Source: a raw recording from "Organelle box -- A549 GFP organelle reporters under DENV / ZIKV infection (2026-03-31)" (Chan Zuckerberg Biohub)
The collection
Live A549 human lung adenocarcinoma cells, each well carrying one GFP-tagged organelle marker, were filmed uninfected or after Dengue or Zika virus was added, to follow organelles over time. With this marker there are 9 Dengue fields (well C6), 9 Zika fields (D6) and 17 uninfected fields (A6, B6).
This movie: one field of Dengue well C6, two grey panels. Left: GFP-tagged RAB11A, a marker for recycling endosomes, as the archive's maximum projection, which may not span the cells' whole depth; shown at reduced size with gamma 0.7 and fixed contrast, so the brightest parts can saturate. Right: one plane of label-free phase reconstructed from brightfield. Spinning-disk confocal, 0.352 µm per pixel. Only 4 frames, at 0, 6, 12 and 18 h after the first; filming began a few hours after virus was added, exact delay and dose not given. No channel shows which cells are infected. Cells can move, divide or detach unseen between frames. Bleaching, drift and focus are uncorrected. Fields of one well may overlap and are not independent replicates.

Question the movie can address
Do the distribution and brightness of RAB11A, and the cells' shape and number, change over 18 h in a virus-exposed well, and does this differ from uninfected wells?

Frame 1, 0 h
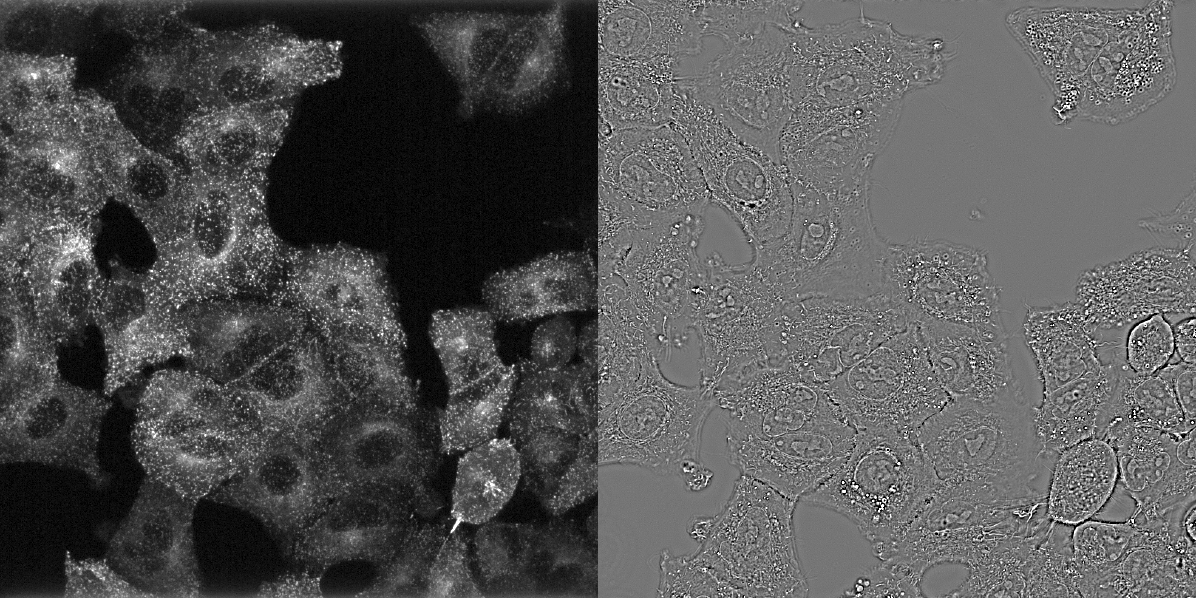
These A549 cells, an epithelial line from human lung tumour, keep a dispersed, intact-looking recycling system. RAB11A is a small GTPase that, bound to GTP, sits on recycling endosomes and recruits motors and tethers that return receptors and adhesion proteins to the plasma membrane; its inactive form is largely cytosolic. In other work, dengue virus enters by endocytosis, with some strains passing through RAB11 endosomes on the way in (Vero cells, PMC3436767), then replicates on remodelled ER and leaves through the secretory pathway. The experiment asks whether infection redistributes this compartment or harms the cells.

At this first time point, a few hours after virus was added, RAB11A marks many small puncta throughout the cytoplasm, largely sparing the nuclei. Some cells also concentrate it beside the nucleus, probably in the pericentriolar recycling compartment, and lines of signal follow some cell-cell borders. Marker level varies between neighbours, which may reflect expression or cell thickness and cannot identify infection. Most cells are spread in a patchy sheet with clear nuclei and nucleoli. A few are rounded; the largest shows no nuclear outline and gathers RAB11A into a star-shaped cluster, possibly around a centrosome as it enters or leaves division. An isolated island packed with granules or vesicles holds two nuclei, with a thin RAB11A line between them, so it is probably two joined cells or one binucleate cell. I see no widespread damage, so this serves as the field's starting reference, not an uninfected baseline.

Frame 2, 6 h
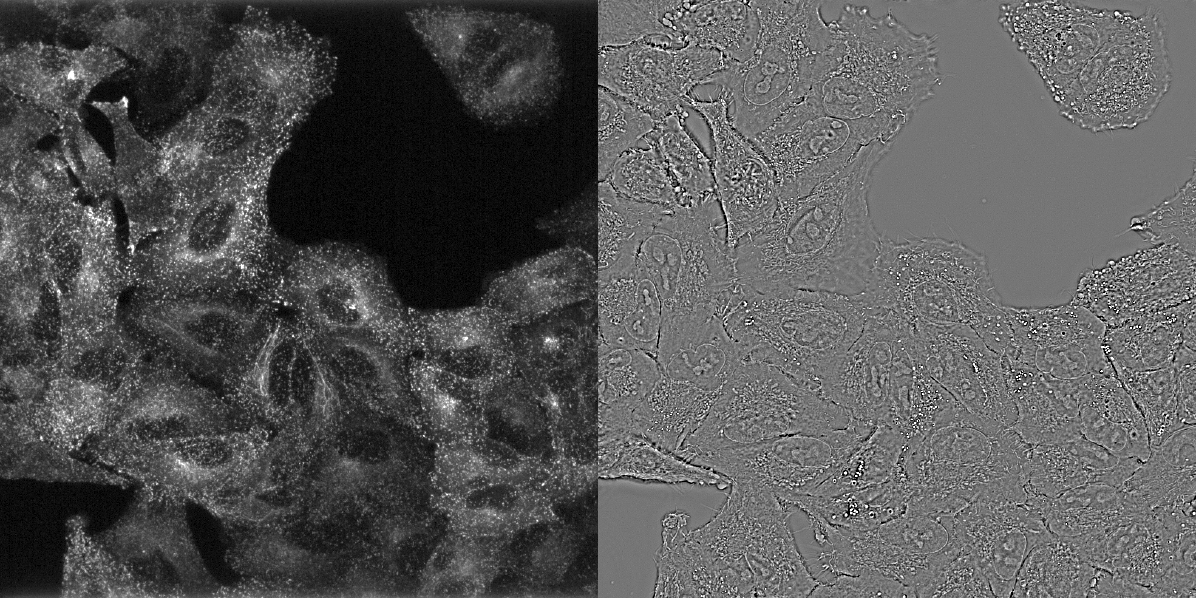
The A549 cells remain motile and adherent, and have rearranged into a more continuous sheet. Several gaps have closed, cutting the open area from about a quarter to a fifth of the field, and the cluster beside the large opening now meets the main sheet. No rounded cells remain in that cluster, where flat cells with clear nucleoli lie instead; the rounded ones may have divided, respread or left.

On the far side of the sheet the opposite happens: neighbours that touched at 0 h have contracted apart, leaving new narrow slits. One contracted cell there has lost its nuclear outline and nucleoli, holds rod-like bodies, and has RAB11A spread across it with little nuclear shadow, so it is probably condensing its chromosomes for mitosis. The narrow pair beside it could be recent daughters.

RAB11A recycling endosomes are still mostly dispersed puncta, with no field-wide collapse or loss of signal. The exception is mid-sheet, where long RAB11A-positive strands flank two adjacent nuclei, in one cell or two closely apposed cells. They are probably recycling tubules drawn out along the cytoskeleton, and fainter strands were already nearby at 0 h. An uninfected field carries similar strands around large nuclei at the same times, so they need no virus.

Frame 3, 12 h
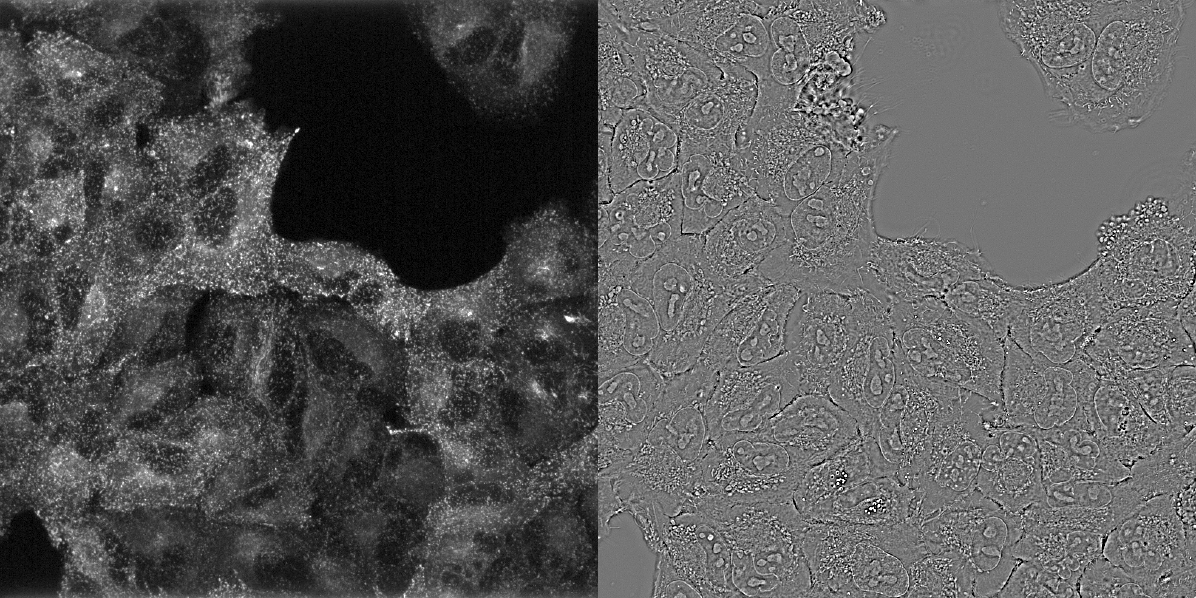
The A549 sheet keeps sealing inside but has lost ground at one free edge. Most slits that opened between neighbours by 6 h have closed and the lower gap has shrunk, so adhesion and motility are largely intact. Along the large open area, the cells form smooth concave edges, probably held under actin tension.

At the upper edge, the broad lobe of flat cell present at 6 h is gone and the margin lies about 30 µm further back, with fine threads trailing into the opening. A refractile, blebbed body sits there, probably the remains of a dying cell that had held this edge, although retraction of a living cell is not excluded. Across the opening, another cell carries a dense cluster of blebs beside still-clear nuclear outlines; small beads already lined its margin at 6 h, so blebbing has grown rather than started. Dengue could cause either, but uninfected fields also contain strongly blebbed cells, and nothing here identifies infection.

RAB11A endosomes remain mostly dispersed puncta. The mid-sheet strands persist as a narrower, fainter bundle beside an elongated nucleus, so the array has not spread through the sheet. This crowded area is about 15% dimmer than at 0 or 6 h while the cells as a whole keep their brightness, which fits local cell height, focus or marker level better than a shared loss of recycling.

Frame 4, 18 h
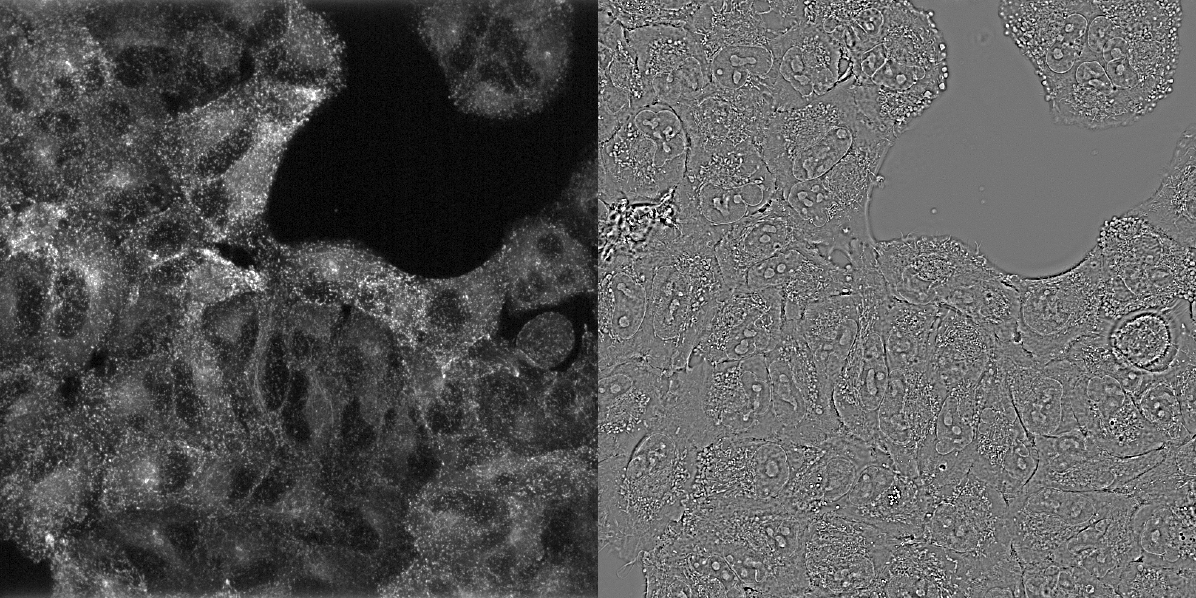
The A549 sheet has regained its lost edge and keeps turning over cells, without spreading collapse. The blebbed body at the upper edge is gone, probably shed or carried away, and the margin has advanced about 30 µm back to its earlier line, where flat cells with clear nuclei now carry a row of small beads or blebs. A similar refractile body lies at the opposite side of the sheet; it could be a new death or drifted debris.

The cell across the opening still blebs along its free edge and now also on its opposite flank. It remains attached, with several nucleus-like areas free of RAB11A, so its stress has lasted without proving lethal. The isolated island, too, has a beaded rim, and holds at least three and probably four nuclei where two lay at 12 h, which fits division there. Such beaded margins also occur in uninfected fields.

Next to the blebbing cell, another has rounded up, with RAB11A puncta throughout and no dark nucleus. This fits mitosis, with the nuclear envelope gone, but a detaching or dying cell is possible.

RAB11A endosomes remain mainly dispersed puncta. They crowd at the tip of one cell beside a small new dark gap, probably where neighbours pulled apart. The mid-sheet strands persist as thin, long tracks, still local. I see no field-wide dengue signature: puncta and brightness hold steady here as in four uninfected fields, but without infection labels an effect in some cells cannot be excluded.

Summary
RAB11A recycling endosomes return internalised receptors and adhesion proteins to the plasma membrane, supporting contacts and movement; in other work a RAB11 effector, RCP, aids A549 motility (PMC5739595). Some dengue strains pass through RAB11 endosomes during entry into Vero cells (PMC3436767).

At 0 h, RAB11A marked dispersed puncta, with perinuclear concentrations in some cells, in a patchy sheet containing a few rounded cells. By 6 h, several gaps had closed and a separate cluster had joined the sheet, while other neighbours contracted apart, one probably entering mitosis, and long RAB11A-positive strands flanked nuclei mid-sheet. By 12 h, the sheet was more crowded, but its upper edge had retreated about 30 µm beside a refractile, blebbed body, suggesting a death, and another edge cell blebbed strongly. By 18 h, the edge had been refilled and the body was gone, a similar one lay elsewhere, the edge cell still blebbed, and one cell had rounded up, possibly in mitosis. The strands persisted locally while RAB11A stayed mainly punctate. The sheet remained adherent and active, with isolated stress or death.

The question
Partly. RAB11A changes only locally: strands appear prominently at 6 h and persist. Across the cells, median brightness stays within about 7% over 18 h, so I see neither a field-wide loss nor strong bleaching; the crowded mid-sheet alone dims by about 18%, which cell height, focus or marker level could explain. Cells pack together, covered area rises from about 73 to 85% of the field, and by rough count by eye nuclei rise from about 40 to more than 50. Death looks sporadic.

Four uninfected fields from two wells look similar: mainly dispersed puncta with perinuclear concentrations, median brightness steady within about 7%, and cases of RAB11A strands, blebbed cells and rounded cells. Their covered area rises more (by about 23–37 points), but another dengue field gains about 30, so this field's slower filling is not evidence of infection. No dengue-specific difference is visible in this sample. With one dengue well, few fields and infected cells unidentified, a small or single-cell effect remains open; all 9 dengue and 17 uninfected fields, replicate wells and an infection stain are needed.

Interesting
1. The mid-sheet RAB11A strands persist in roughly the same region from 6 to 18 h. Similar strands wrap large nuclei in an uninfected field, in a spread cell at a free edge, which favours tubules aligned with the cytoskeleton over folds between squeezed cells and argues against a virus-specific structure. Confidence is high that strands recur and occur without virus, low on their nature or on whether they are the same structures. Test with microtubule, intermediate-filament and membrane dyes, z-stacks and nocodazole.

2. Small gaps close, yet the large opening persists, shrinking only from about 7,900 to 6,000 µm², with smooth concave margins. The bordering cells are about 30% brighter in RAB11A than the interior at 0, 12 and 18 h and about 10% brighter at 6 h; uninfected edges range from 13% dimmer to 23% brighter. Edge tension may balance protrusion, with recycling supplying the margin, but which cells happen to lie there, or their thickness, could set the brightness. Confidence is high for the persistence, low for the mechanism. Test with actin and myosin imaging, frequent frames and RAB11A depletion.

3. The isolated island shows two nuclei from 0 to 12 h and at least three, probably four, at 18 h. Its granules look sparser at 12 h but fill it again at 18 h, with a beaded rim, so they fluctuate or shift with focus rather than clear. Division between 12 and 18 h, in joined cells or a multinucleate one, is the simplest reading. Confidence is moderate for the nuclei, low for the cause. Test with nuclear, membrane and lysosome or lipid dyes, filmed every few minutes.

